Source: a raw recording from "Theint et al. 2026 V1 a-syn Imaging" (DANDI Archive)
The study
The authors inject the primary visual cortex (V1) of Thy1-jRGECO1a mice with alpha-synuclein pre-formed fibrils, which seed aggregates, or a control solution, then image the awake mice through a cranial window over the following months. They ask how cortical alpha-synuclein pathology affects spontaneous and visually evoked neuronal activity.

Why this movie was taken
It is one of many recordings made to compare activity between treatments and times; nobody chose it for what it shows. It is 6 months after injection; which injection this mouse had is not stated. Two-photon imaging of upper-layer V1, head-fixed. jRGECO1a brightens when neurons and their processes fire; it does not report aggregates. Left: fluorescence. Right: same field, dF/F against each pixel's 30th percentile, black 0% to white +60%; faint flickering grain is photon noise. By protocol, gratings drifting in one of 8 directions were shown to the opposite eye for 1 s, with 3 s gray between; onset times and directions are unknown. Clip 0 to 59.6 s, 150 frames, 0.4 s each (4 raw frames averaged, 10 Hz), an excerpt of a longer recording. Pixels 1.1 µm. Rigidly aligned; motion in depth remains; smoothed; may be rotated or mirrored.

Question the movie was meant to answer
Which cells or processes in this field change in fluorescence during grating viewing, when, and how strongly?

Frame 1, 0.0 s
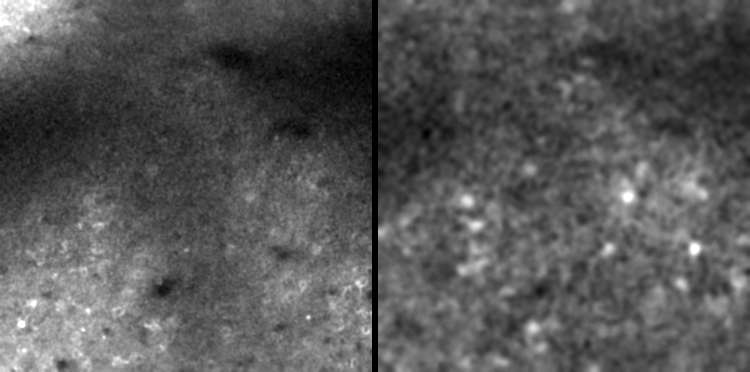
The tissue is upper-layer V1 in an awake mouse, where the Thy1 promoter drives jRGECO1a mainly in excitatory pyramidal neurons (PMC6181368). When these cells spike, calcium enters through voltage-gated channels and the sensor brightens within a fraction of a second, then fades. Their dendrites and axons form the mottled neuropil, which also carries local and long-range input. The broad dark bands are probably shadows of surface vessels, and smaller dark gaps may be vessels or unlabelled cell bodies. A few ring-like profiles beside the lower vessel-free tissue suggest somata with sensor-poor nuclei. Fixed bright puncta in the raw fluorescence need not be active; in other work jRGECO1a accumulates in lysosomes as bright, poorly responsive puncta (PMC4846379).

Mouse V1 neurons often prefer particular grating directions, so each drift should recruit a different subset, on top of spontaneous and arousal-related firing. The study asks whether seeded alpha-synuclein pathology alters this.

The clip opens with the network already active: diffuse dF/F averages about 20%, so much of the neuropil is probably carrying input, and two compact sites approach or reach +60% above several weaker ones. The sites could be small somata or dendrites cut in cross-section. One frame cannot separate evoked from spontaneous firing.

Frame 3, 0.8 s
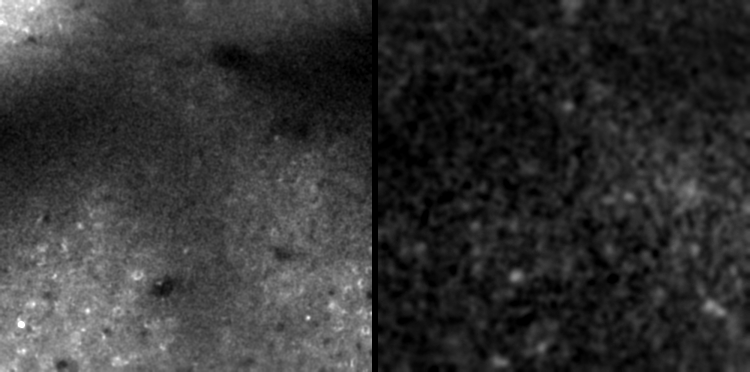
The field quiets from its starting level: within 0.8 s diffuse neuropil signal falls from about 20% to 7%, and most compact sites fade. Calcium being cleared after a shared bout of input or firing fits this speed, since jRGECO1a half-decay is 0.1 to 0.2 s in Thy1 mice and about 0.4 s after viral expression (PMC6181368). The drop also reaches the vessel-shadowed tissue, which is labelled too, and the fixed rings and puncta keep nearly the same contrast as the haze around them fades. Loss of neuropil signal therefore explains the fall better than a large shift in depth.

The sites do not fade in step. At 0.4 s a second spot stands beside the strong central one, and one in the left group sharpens above a faint streak, perhaps a dendrite; by 0.8 s all are weak or gone. A ring-like pyramidal soma, the one nearest the lower dark gap, instead climbs through 0.4 and 0.8 s to moderate dF/F while its neighbours decline, so it probably fired. Nothing in these frames ties the decline to the end of a grating.

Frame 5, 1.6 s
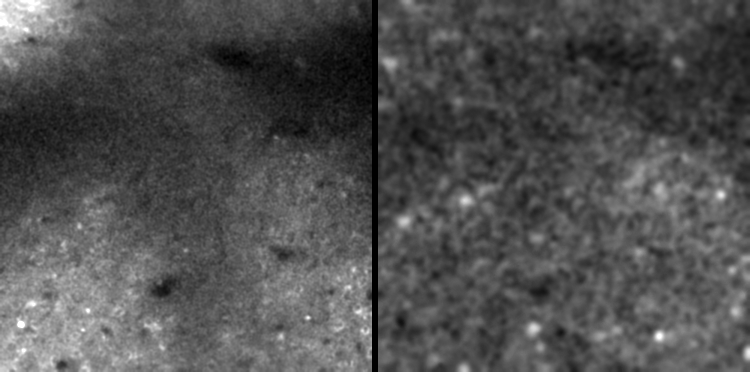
The local network becomes active again, first in one neighbourhood and then across the field. By 1.2 s diffuse dF/F strengthens in a neuropil patch around the smaller upper dark gap, where it was already faintly raised, and a compact site stands out within it. This suggests shared synaptic input or firing among many fine processes. By 1.6 s the rise reaches nearly the whole field at about 20%. It is diffuse, with no matching gain in the fixed rings and puncta, as expected if it comes from labelled neuropil rather than from a change in overall brightness. The vessel-shadowed bands rise by a similar fraction in the raw fluorescence; they look weaker in dF/F because dim tissue is damped there.

Compact sites recruit unevenly: one low in the field is already visible at 1.2 s and strengthens by 1.6 s, whereas two on the opposite side appear only at 1.6 s, perhaps along one dendrite.

The ring-like soma noted at 0.8 s has faded from dF/F and raw fluorescence together. Because raw brightness is the calcium signal in a dim cell, this is what clearance after a short burst should look like. A grating response or arousal could explain the shared rise, but neither is established.

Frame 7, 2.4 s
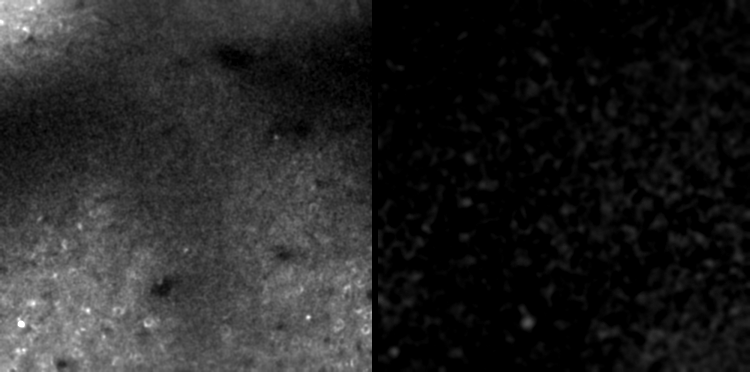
The local network returns to near baseline, ending the rise seen at 1.6 s: dF/F falls by roughly half by 2.0 s and is close to zero almost everywhere by 2.4 s. Calcium clearance after a brief bout of input or firing is easily this quick, and the fall takes in vessel-shadowed tissue because its neuropil shared the rise. Several ring-like profiles, probably pyramidal somata, look clearer in raw fluorescence at 2.0 and 2.4 s. Their contrast in absolute terms hardly changes, so they mainly emerge as the surrounding neuropil dims, and no shift of the focal plane is needed.

Most compact sites, including the strongest near the bottom, fade by 2.0 s. One near the side edge stays moderate until then and is lost by 2.4 s. A site below the lower dark gap outlasts them, weakly, and lies on one of the rings, so residual calcium in that cell probably explains it. No grating response can be assigned.

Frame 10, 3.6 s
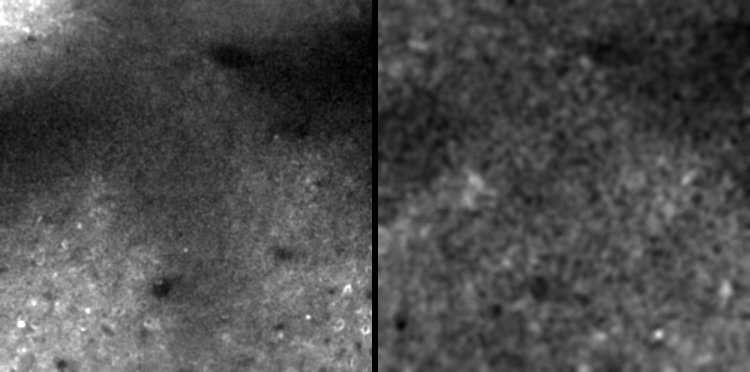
The local network falls silent, then enters a second shared rise, about as strong as the first. dF/F reaches its lowest level at 2.8 s, climbs modestly by 3.2 s and reaches nearly 20% across much of the tissue by 3.6 s. Neuropil on both sides of the vessel shadow forms brighter patches, as expected if many fine processes share input; the shadowed bands rise by nearly the same fraction in raw fluorescence, although damping of dim tissue hides this in dF/F.

Individual sites differ. A small ring-like soma low in the field brightens at 3.2 s and is gone by 3.6 s, when sites near the opposite side stand out instead. Rings that were clear at 2.4 s look fainter at 3.6 s mainly because the neuropil around them is brighter. The brightest fixed punctum rises far less in dF/F than its surroundings, which argues against a uniform brightness gain and fits poorly responsive, perhaps lysosomal, sensor.

This rise starts about 2 s after the last, but gratings begin every 4 s, so at most one can be an onset response. Spontaneous or arousal-linked activity probably explains the other.

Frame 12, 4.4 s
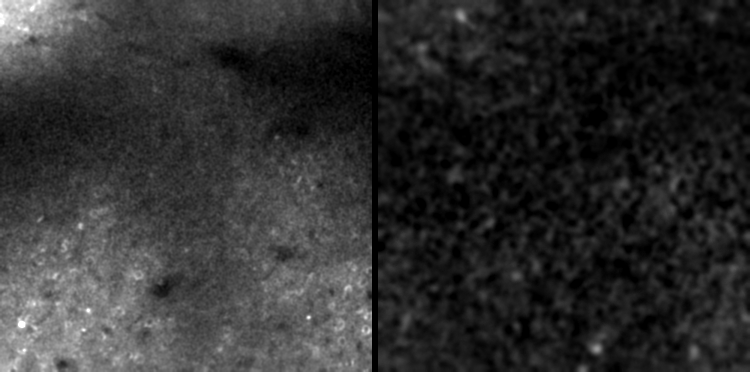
The shared rise ends as the local network falls back: diffuse dF/F drops by about a quarter by 4.0 s and to roughly a third of its peak, about 6%, by 4.4 s. Ring-like somata again look clear in raw fluorescence at 4.4 s, as at 2.4 s. This repeated pairing of clear rings with low dF/F is expected if the neuropil brightens and dims around rings that stay in focus, because their own contrast barely changes. Calcium clearance in the neuropil is therefore the simplest cause of the fall.

A few sites run against the falling background and are better candidates for firing. As the neuropil patches of 3.6 s fade, one site beyond the vessel shadow and two low in the field stand out at 4.0 s, the strongest reaching about +60%, while a weaker one appears in mid-field. By 4.4 s all have dimmed, the upper leaving a short faint streak, perhaps a dendrite. Brief, separate calcium transients fit. No grating can be assigned.

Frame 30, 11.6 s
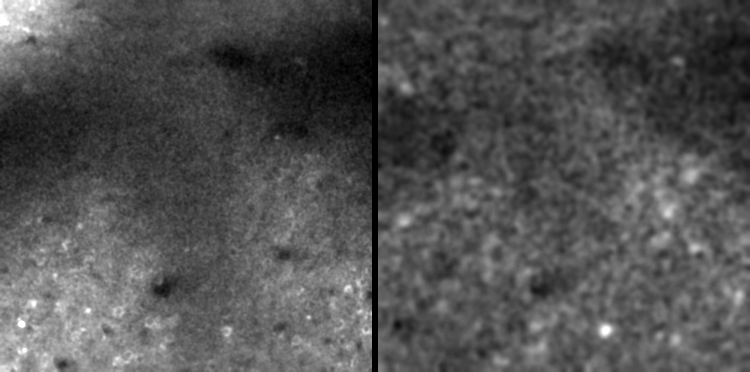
Two pyramidal cells probably fire strongly. One near the side edge is the clearest candidate event so far: at 6.8 s a compact, soma-sized profile exceeds the +60% ceiling and stands out as filled and bright in raw fluorescence. It is absent at 5.6 s, dims through 7.2 s and is gone by 8.0 s, as a short spike burst followed by calcium clearance should be, and it had brightened less strongly at 3.6 s. Below the lower dark gap, another soma jumps at 6.0 s and stays raised until 7.6 s, so it probably fires more than once.

The wider network does not hold steady. Shared rises of about 15% peak at 6.0 and 6.8–7.2 s around a dip at 6.4 s, and a weaker one at 8.4 s is mainly in tissue beyond the upper vessel shadow. After near-silence at 8.8–9.6 s the field climbs through 10.4 s to roughly 20% at 11.6 s, matching the rises of the first 4 s. Neuropil beside the vessel shadow is brightest then, with several compact sites inside it, while a ring-like soma low in the field brightens strongly.

Shared input or arousal is plausible for these rises. Which gratings were shown, and when, remains unknown.

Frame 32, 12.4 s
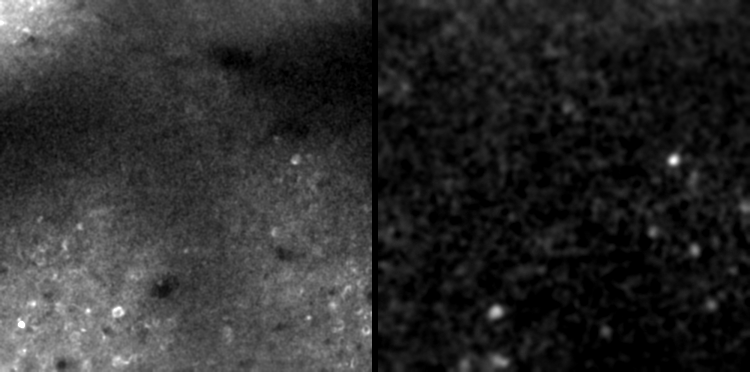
Individual cells become active as the shared neuropil signal subsides, so somatic firing separates from the background here more clearly than before. Diffuse dF/F falls partway by 12.0 s and nears zero by 12.4 s, yet two soma-sized sites reach about +60% at 12.0 s and remain strong at 12.4 s: one below the vessel shadow, the other a ring-like pyramidal cell low in the field. The second is the better firing candidate, since its ring was already visible at 11.6 s and then brightened while keeping its dark nucleus. The first was not evident before, but a dim cell at rest would appear in just this way when it fires, and the structure around it holds steady.

The soma bright at 11.6 s stays strong at 12.0 s and is faint by 12.4 s, consistent with an earlier burst and calcium clearance. A thin streak briefly joins two weaker sites at 12.0 s, perhaps a dendrite. Several cells reaching their peak within 0.4 s of each other could share a visual drive, or follow other common input, but these frames alone cannot assign a grating.

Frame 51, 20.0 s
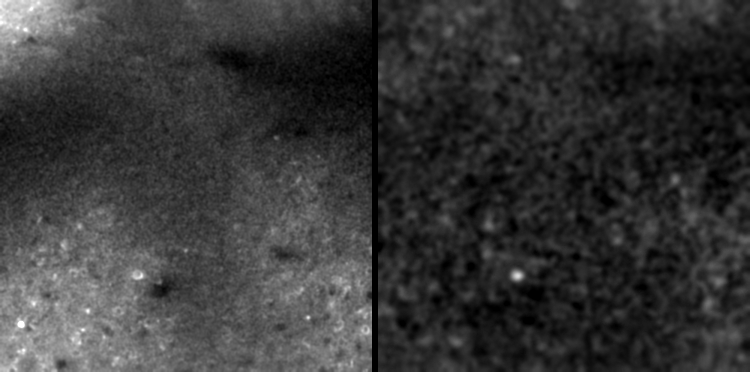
The network goes through a run of shared rises, with few strong somatic events, before a single cell stands out. By 13.6 s diffuse dF/F is moderately raised while the two somata bright at 12.4 s have dropped out, consistent with calcium clearance. The field is near zero at 14.4 s, shows weaker rises at 15.2 and 16.4 s, rises again at 18.8 s, collapses by 19.6 s and has begun another rise at 20.0 s. The 16.4 s rise is regional, about 20% in tissue beyond the upper vessel shadow but only 7–8% in the lower tissue, and one soma in that tissue nears +60%. That bias suggests local input. The 13.6 s rise follows the 11.6 s one by only 2 s, so both cannot be grating onsets.

At 20.0 s the ring-like pyramidal soma nearest the lower dark gap climbs to nearly +50%, having been inconspicuous at 18.8 s and faintly raised at 19.6 s, while its neighbours barely change. It is the cell that brightened at 0.4–0.8 s. A brief spike burst is probable, since its ring and dark nucleus stay in place as it brightens.

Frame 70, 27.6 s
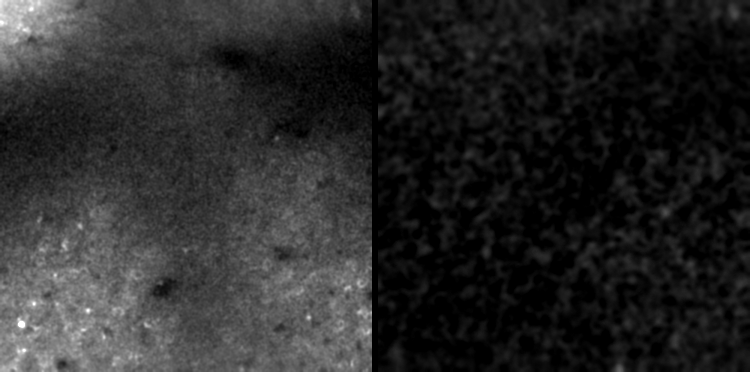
The local network passes through two more shared rises and then enters its quietest stretch so far, while a few cells still act separately. The soma bright at 20.0 s peaks at 20.4 s within a rise of about 14%, a second soma below the vessel shadow peaks with it, and another low in the field follows at 20.8 s; all are lost by about 21.6 s, which fits short spike bursts and calcium clearance. Diffuse signal is near zero at 21.2 s. At 22.0 s one soma beyond the upper vessel shadow stands out almost alone, near +50%. The field rises to about 16% at 23.2 s and then falls to almost nothing by 24.0 s, apart from a brief weak rise at 24.8 s.

Against the following silence two compact sites are visible at 25.2 s. The one at the side edge is fading from a peak at 24.8 s, so a brief burst in one cell is plausible.

A weak rise of about 5% at 26.4 s favours the lower tissue, unlike the 16.4 s rise, which favoured tissue beyond the upper shadow, so the source of input probably differs. A site at the bottom border, active at 21.2 s, brightens again from 25.6 s, before this rise, perhaps through repeated firing, though border motion could mimic it. No grating can be assigned.

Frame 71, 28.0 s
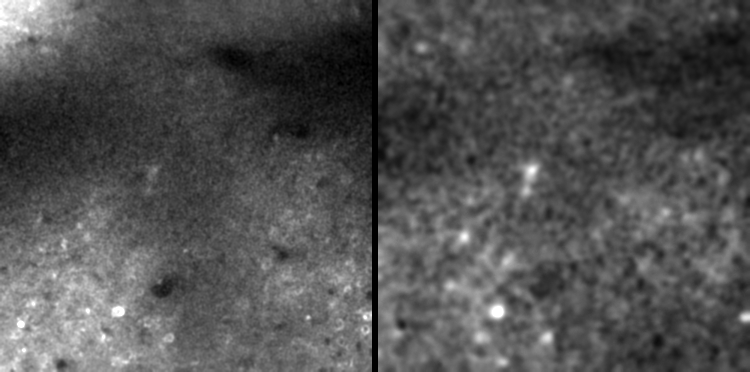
The local network jumps out of its quiet stretch within 0.4 s: diffuse dF/F goes from near zero to roughly 20% across the field, including the vessel-shadowed tissue, while several sites brighten far more than the neuropil around them. The strongest, a compact pyramidal soma beside the lower dark gap, exceeds the +60% ceiling and turns its faint ring into a bright profile in raw fluorescence. A spike burst at this speed fits jRGECO1a's fast rise. It is the same low-field cell that fired at 12.0 s, 16 s or four grating cycles earlier, which would suit a cell tuned to one orientation if directions were shown in a fixed order. An edge site also brightens strongly, and two linked sites below the vessel shadow coincide with a faint raw streak, perhaps one dendrite.

The fixed rings and the dark gap stay recognisable through the jump, and the brightest punctum does not dim, though it lags its surroundings in dF/F. Shared input to the neuropil therefore explains the rise better than a change of depth, although small motion is not excluded. An evoked response is possible.

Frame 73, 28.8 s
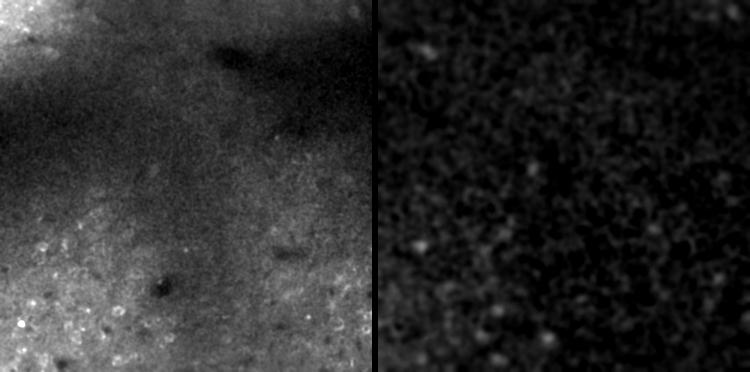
The local network falls back to near baseline within 0.8 s, while several cells outlast the shared neuropil signal. The strongest pyramidal soma, beside the lower dark gap, drops from above +60% to roughly +50% at 28.4 s and about +20% at 28.8 s. Its ring and dark nucleus remain clear in raw fluorescence throughout, so calcium clearance after a short spike burst explains the event well. A ring-like soma low in the field also decays slowly, and the probable dendrite below the vessel shadow fades with its raw streak.

At 28.4 s two new soma-sized sites appear, one beside a faint streak. Their rings brighten in raw fluorescence at the same moment and fade by 28.8 s, as expected for dim cells that fire briefly just after the shared rise, though passage through focus is not excluded. Neuropil around the labelled somata stays raised longest, at about 8% against 3% in tissue across the lower gap. Uneven input or uneven firing of local processes could cause this. A single response cannot be assigned to a grating.

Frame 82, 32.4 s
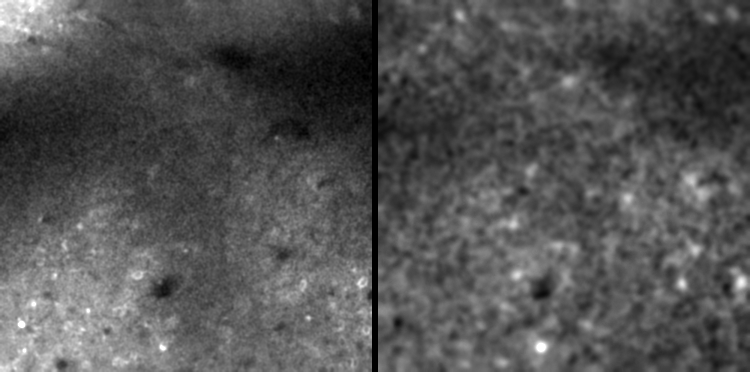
The local network goes silent, then mounts another strong shared rise. By 30.0 s dF/F is essentially zero everywhere. One soma-sized site near the lower border brightens on its own at 29.6 s, and at 30.4 s a few isolated sites flicker up, one beside the lower dark gap, and are lost by 31.2 s. Diffuse signal then climbs to about 13% at 32.0 s and roughly 20% at 32.4 s, in the vessel-shadowed bands as elsewhere, suggesting widespread input to the neuropil.

Within this rise, a compact, soma-sized body below the lower gap brightens early: it is already strong at 32.0 s, having been silent at 31.6 s, and reaches about +60% at 32.4 s as it brightens in raw fluorescence, so a spike burst is plausible. It sits where a cell fired at 20.8 s. Sites near the side edge also strengthen.

Rings look fainter as the neuropil around them brightens, while the brightest punctum again rises little in dF/F. This rise follows the 28.0 s one by 4.4 s, close to the grating cycle, so an evoked response is possible.

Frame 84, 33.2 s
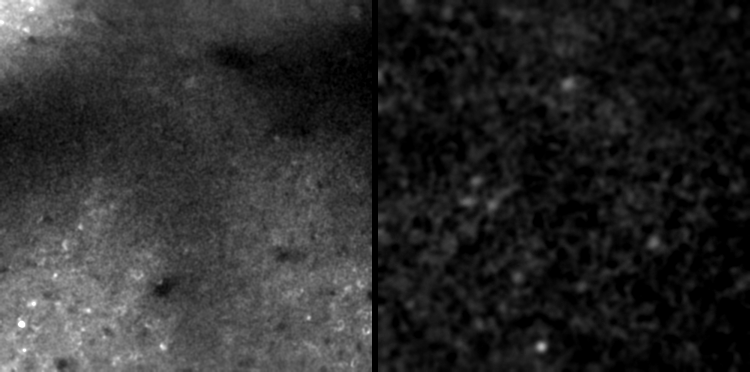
The shared rise collapses to near baseline within 0.8 s, while three pyramidal somata peak or hold as it declines. At 32.8 s, with diffuse dF/F partly down, the cell low in the field is still near +60%, joined by the ring-like soma nearest the lower dark gap and another in tissue near the upper vessel shadow. Both of these were already raised at 32.4 s and brighten as rings in raw fluorescence, so short spike bursts are plausible. The soma nearest the gap also fired at 0.8 and 20.0–20.8 s. The first of those is exactly 32 s earlier, the length of a full set of eight gratings at one every 4 s.

By 33.2 s the lowest cell and the upper one remain moderate, but the soma beside the gap is faint. The lowest cell stays visible in raw fluorescence as it dims, which favours calcium clearance, and the same explanation suffices for the other two.

Edge sites bright at 32.4 s are lost by 32.8 s, and a few weak sites persist or emerge at 33.2 s. Staggered firing after shared input could explain this sequence. The 32 s return of one cell hints at a direction-selective grating response, but a single repeat does not prove it.

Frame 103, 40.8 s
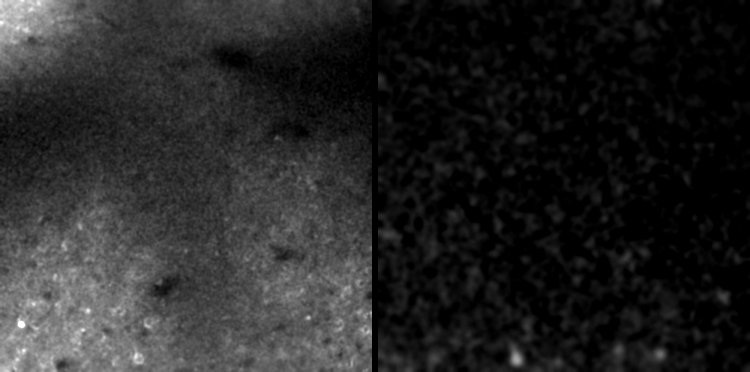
The local network alternates between near-silence and shared rises. A brief one of about 12% at 33.6 s ends by 34.4 s; another builds from 35.6 s, mainly in the lower tissue, to about 14% at 36.4 s and is gone by 36.8 s; after the deep quiet of 38.0–39.2 s a nearly field-wide rise peaks at 39.6 s and falls to a faint remnant by 40.4–40.8 s. The rises at 28.0, 32.4, 36.4 and 39.6 s are 3 to 4.4 s apart, which fits grating-evoked input better than before, although the 33.6 s rise is too close to 32.4 s to be another onset.

Several pyramidal somata act separately. One near the side edge brightens at 33.6–34.4 s and is bright in raw fluorescence, so a spike burst is plausible. At 36.0 s two somata near the lower border fire together; the same pair fired together at 4.0 s, 32 s or eight gratings earlier, which again hints at a direction-selective response. At 38.4–38.8 s one site below the vessel shadow is nearly alone. At 40.8 s a ring-like cell near the lower border begins to brighten.

At 38.4 s all tissue drops by a similar fraction below baseline, vessel-shadowed bands included, while ring contrast is steady, so a lull in neuropil input is the likeliest cause.

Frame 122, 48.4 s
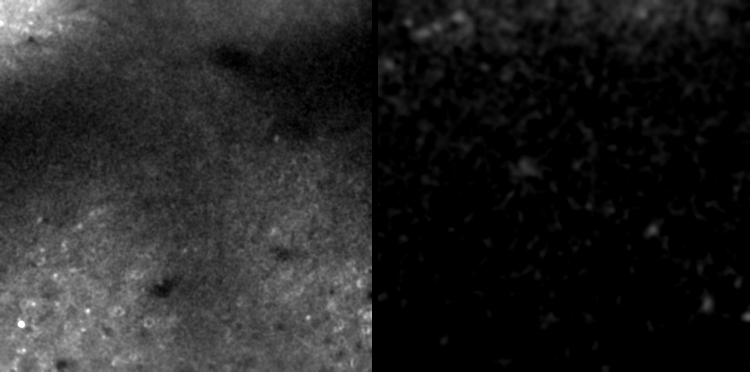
One pyramidal soma below the lower dark gap fires again and again here. It brightens at 41.6 s, is almost lost by 42.8 s, returns to about +60% at 43.2–43.6 s, is gone by 44.8 s, and has smaller transients at 46.0 and 46.8–47.6 s. Its ring brightens in raw fluorescence with each one and remains faintly visible between them, so calcium bursts and clearance explain it better than arrival in focus. It is the cell that fired at 6.0–7.6 s, not the one active at 28.0 s.

The largest shared rise, about 15% at 41.2 s, precedes these events and brings several somata near the lower border above +50%. Weaker rises follow at 43.2, 45.6 and 47.6 s, so the repeatedly firing cell is only loosely coupled to the network.

Other cells have their own times. At 44.0 s the soma below the vessel shadow that fired at 12.0 s fires again at about +60%, exactly 32 s or eight gratings later, as a direction-tuned cell would if the directions repeat in order. At 45.6 s a soma beyond the upper vessel shadow nears +60%. By 48.4 s about 8% remains in tissue beyond that shadow while the lower tissue is below baseline. The same bias appeared 32 s before, at 16.4 s.

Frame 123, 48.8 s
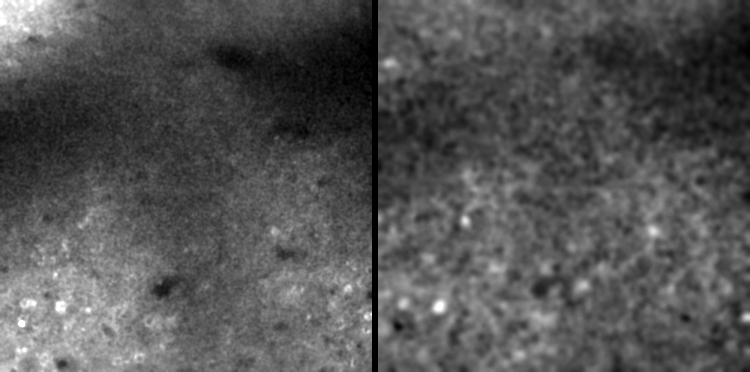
The local network switches within 0.4 s from a weak signal beyond the upper vessel shadow to a shared rise of roughly 20% over the whole field. Vessel-shadowed tissue rises by a similar fraction in raw fluorescence, so synchronous input to labelled neuropil is the likeliest cause. A pyramidal soma near the brightest fixed punctum rises far more, exceeding +60% and appearing as a filled, bright profile in raw fluorescence; a rapid spike burst is plausible, and the same cell was moderately active at 10.4 s. A weaker neighbour brightens too. A small mid-tissue site that had been faintly raised since 48.0 s strengthens beside a faint curved streak, perhaps a dendrite, and a site across the lower gap appears with the rise.

The fixed rings and puncta look fainter mainly because the neuropil around them is brighter; the brightest punctum itself does not dim but lags its surroundings in dF/F, as at 28.0 s. A small depth shift is not excluded, but little in the structure requires one. This jump comes 20.8 s after that one, within 0.8 s of a 4 s rhythm, so it could follow a grating, although its size sets it apart from the weaker rises just before.

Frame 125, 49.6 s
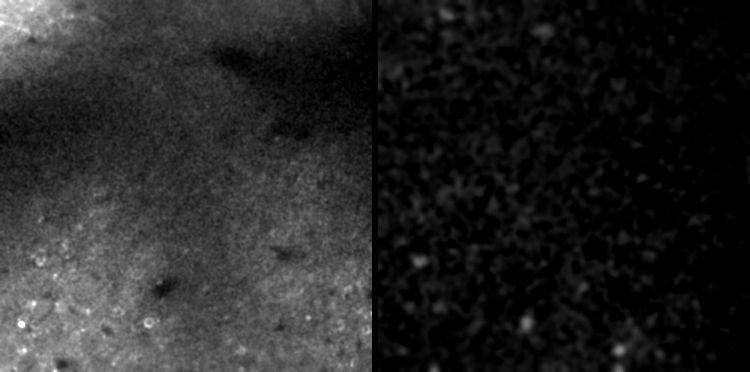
The shared rise collapses as fast as it began: diffuse dF/F roughly halves by 49.2 s and is almost absent by 49.6 s, lasting slightly longer in tissue on the punctum's side of the field. Calcium clearance fits this speed. The rings look sharper again as the surrounding neuropil dims, without a clear change in their own contrast.

The pyramidal soma near the punctum drops from above +60% to about +40%, then becomes faint. It remains visible in raw fluorescence, consistent with decay after a spike burst. The mid-tissue site is lost by 49.2 s, while the one across the lower gap fades more gradually.

One cell-sized site beyond the vessel shadow instead peaks above +50% at 49.2 s, with a faint raw profile, then dims. A brief, delayed burst is plausible. At 49.6 s modest sites appear on several rings. One of these, below the lower gap, is the cell that fired repeatedly from 41.6 to 47.6 s, so it is probably firing again; the others are too weak to judge.

